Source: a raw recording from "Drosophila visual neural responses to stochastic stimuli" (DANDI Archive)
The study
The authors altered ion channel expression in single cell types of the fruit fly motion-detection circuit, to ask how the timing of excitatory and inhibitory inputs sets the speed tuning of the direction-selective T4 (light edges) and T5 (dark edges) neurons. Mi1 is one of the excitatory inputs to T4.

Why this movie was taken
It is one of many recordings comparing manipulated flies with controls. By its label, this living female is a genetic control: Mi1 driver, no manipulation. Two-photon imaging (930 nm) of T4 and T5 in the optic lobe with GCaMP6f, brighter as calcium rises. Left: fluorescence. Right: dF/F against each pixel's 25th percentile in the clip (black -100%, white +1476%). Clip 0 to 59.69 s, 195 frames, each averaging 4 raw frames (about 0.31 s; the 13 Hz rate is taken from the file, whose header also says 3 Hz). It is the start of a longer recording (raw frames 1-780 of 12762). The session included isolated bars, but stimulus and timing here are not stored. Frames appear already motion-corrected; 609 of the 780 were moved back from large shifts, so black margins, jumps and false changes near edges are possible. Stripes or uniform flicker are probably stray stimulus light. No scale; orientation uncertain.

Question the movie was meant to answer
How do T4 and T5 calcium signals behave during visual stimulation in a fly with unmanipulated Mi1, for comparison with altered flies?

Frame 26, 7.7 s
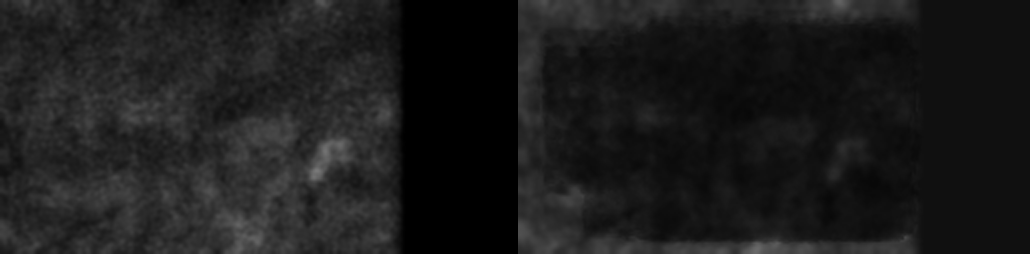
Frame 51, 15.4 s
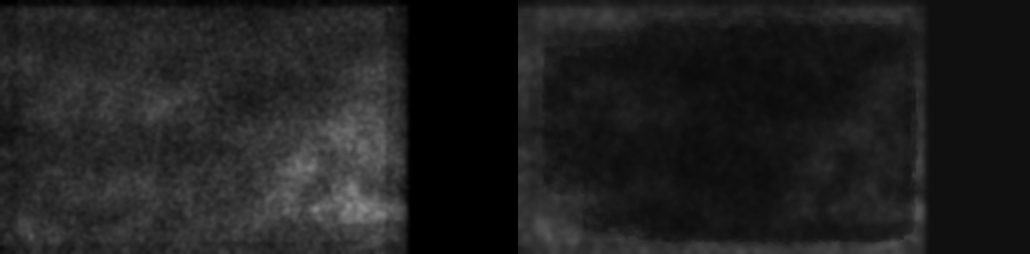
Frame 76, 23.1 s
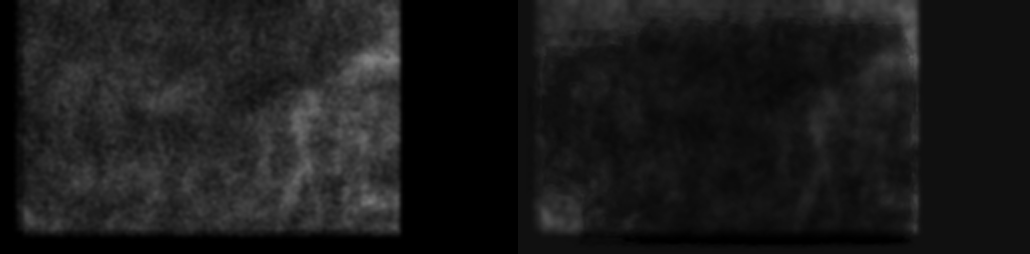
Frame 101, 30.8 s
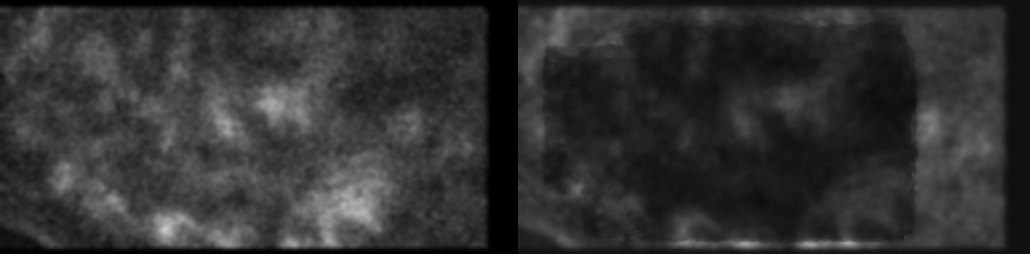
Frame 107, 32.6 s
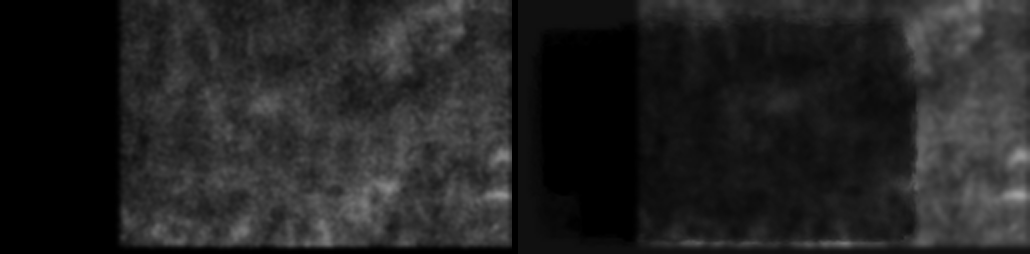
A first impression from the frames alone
Hook responses, reversed waves, first waves and late local responses all fit one 12.3 s clock with two response phases. The notes treat these as separate events. Seen in frames: the far side becomes active at about 7.7-8.9 s (hook), 21.2-21.8 s (border group and bent process), 33.5 s and about 45.8 s (reversed waves), and 56.9-58.2 s (hook). All lie within about 1.5 s of a 12.3 s grid, and the two hook onsets are 49.2 s apart, or 4 x 12.3 s. A second phase, about 3 s later, holds the first two waves (11.7, 24.0 s) and the late local responses (about 36.9 and 48.9-49.2 s). Inference: each cycle probably has two effective visual events. The far side would answer the first event every time, while a crossing wave follows either the first or the second event depending on direction. The late local responses would then be the place of the missing forward wave, not an aftereffect of the reversed wave. If cycle 5 repeats cycle 1, a forward wave should start near 60.9 s, just after this clip.

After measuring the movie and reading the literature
A 12-second stimulus schedule shared by six flies
The roughly 12-second rhythm in this fly's motion-detecting cells is almost certainly the visual stimulus schedule, because five other flies were active at about the same times; a bright or dark edge crossing the screen one way and then back is the likely cause but was not recorded.

T4 and T5 neurons report moving light and dark edges, and their arbors map the visual field. An edge crossing the screen should draw a line of activity across the tissue; an edge going back should reverse it.

What could not be tested comes first. The stimulus log and raw frames after 780 are unavailable, so stimulus identity is inferred and the forecast wave near 61 s is unchecked.

The reader's listed events are there. After correcting a 55 px jump at frame 101, far-side activity starts at about 7.7, 21.5, 33.2, 45.8 and 56.6 s, a 12.2 s spacing. Four of these five cross threshold. The two hooks are the same structure (r=0.95). Waves run forward, forward, reverse, reverse in 4 of 4 steps. But not everything fits: bursts at 28.9 and 52.6 s lie off the clock, and with ten random onsets a 12.3 s grid is filled 27% of the time.

The other flies decide it. All five share the timing (mean r=0.43 across six flies, shuffled maximum 0.17). Wave direction agrees in 16 of their 20 steps, with one opposite and three unclear. The clock is therefore the stimulus schedule in these six flies, five controls and one CT1 RNAi fly.

The steps probably alternate between light and dark edges. In 5 of 5 other movies the darkest areas switch between two levels whose plateaus outlast calcium transients. This is weaker than it looks: in 3 of 5 the same areas also follow fast neural signal, and the main fly's background is unreadable. A two-step repeat beats a one-step repeat in 4 of 5 other flies, once barely, but not in other6 or the main fly. Step-5 early maps match step 1 best in 4 of 5 flies; in other2 step 3 matches better.

Two visual events per cycle are not required. One edge meeting different map positions gives hook, near corner, far end on the way out (8.0, 11.7, 13.5 s) and far end, near corner, late local response on the way back (33.2, 34.5, 36.9 s). A response to edge appearance is not excluded.

Processing: averaging four raw frames limits timing to about 0.3 s and cannot make 12 s cycles. Shifts and black margins can create local false changes and may explain the 29 s burst, but movies with few or no large shifts show the waves. Absolute times depend on the 13 Hz rate taken from the file. Taking only the first 60 s leaves just five steps.

The nearest opened paper, PMC13211874, states that T4/T5 recordings always began with ON and OFF edges in four directions. The source paper could not be opened. Only the schedule's recovery is new; the biology is expected.

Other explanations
1) Two effective visual events per cycle (the first reader's model), about 20%. For: two response phases about 3-4 s apart in the main fly; early local responses at about 9-11 s before the 12 s wave in other flies. Against: the dark-area signal shows a gradual change per step, not two steps, though it is contaminated. One edge crossing a retinotopic map gives early and late phases that swap with direction: hook, near, far at 8.0, 11.7, 13.5 s; then far, near, late local at 33.2, 34.5, 36.9 s. Whether the late local responses are the hook structure was not tested; by eye they lie beside it. No receptive fields are available.
2) Late local responses as an aftereffect of the reversed wave, about 10%. Timing alone cannot exclude it.
3) Internal rhythm of the fly, under 1%. Against: shared timing from recording start in six animals.
4) Motion or registration artefact, under 3% for the waves. Against: movies with few or no large shifts show them. It may explain the 29 s burst, which precedes the field jump at frame 101.
5) Chance fit to a grid: possible from the main clip alone, not for timing shared by six flies.

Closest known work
Nearest: PMC13211874 (opened, passages). Same: T4/T5 recordings always started with ON and OFF edges moving in four directions, used for automatic ROI selection. Differs: another study, on C2/C3 feedback neurons, 20 deg/s edges, no travelling waves or 12 s step in the passages read. PMC5047565 (opened, passages): separate T4/T5 terminal regions respond to each motion direction. Differs: gratings, no light/dark edges. PMC5582866 (abstract only): T4 prefers brightening, T5 darkening, four direction subtypes. Left as new: only the recovered timing of an unstored stimulus in these files, a fact about the dataset rather than new biology.

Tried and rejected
Stray light in the main movie: background too noisy and shifted to read. Fixed-lag pixel correlations: near zero at 12.3 s and 0.11-0.13 at 24.6 s in other2 and other3, about equal at both in other4, and against the two-step repeat in other5 (-0.03 against 0.16) and other6 (-0.36 against 0.08), where slow drift dominates. Step-map correlations, mean of five flies: odd-odd 0.36-0.46, even-even 0.21, odd-even 0.08-0.32; other5 and other6 have single pairs that go the other way. Main-movie maps before the 55 px alignment compared different tissue and were discarded. A first direction test, by peak time of strong pixels, was unclear or opposite in several steps because slow and early responses were mixed in; windows set on the waves and transient pixels gave the counts used. These windows were chosen after seeing the kymographs. One ROI script failed on an array width and was rerun. The 60.9 s forecast is untested: clips end at 59.7 s.

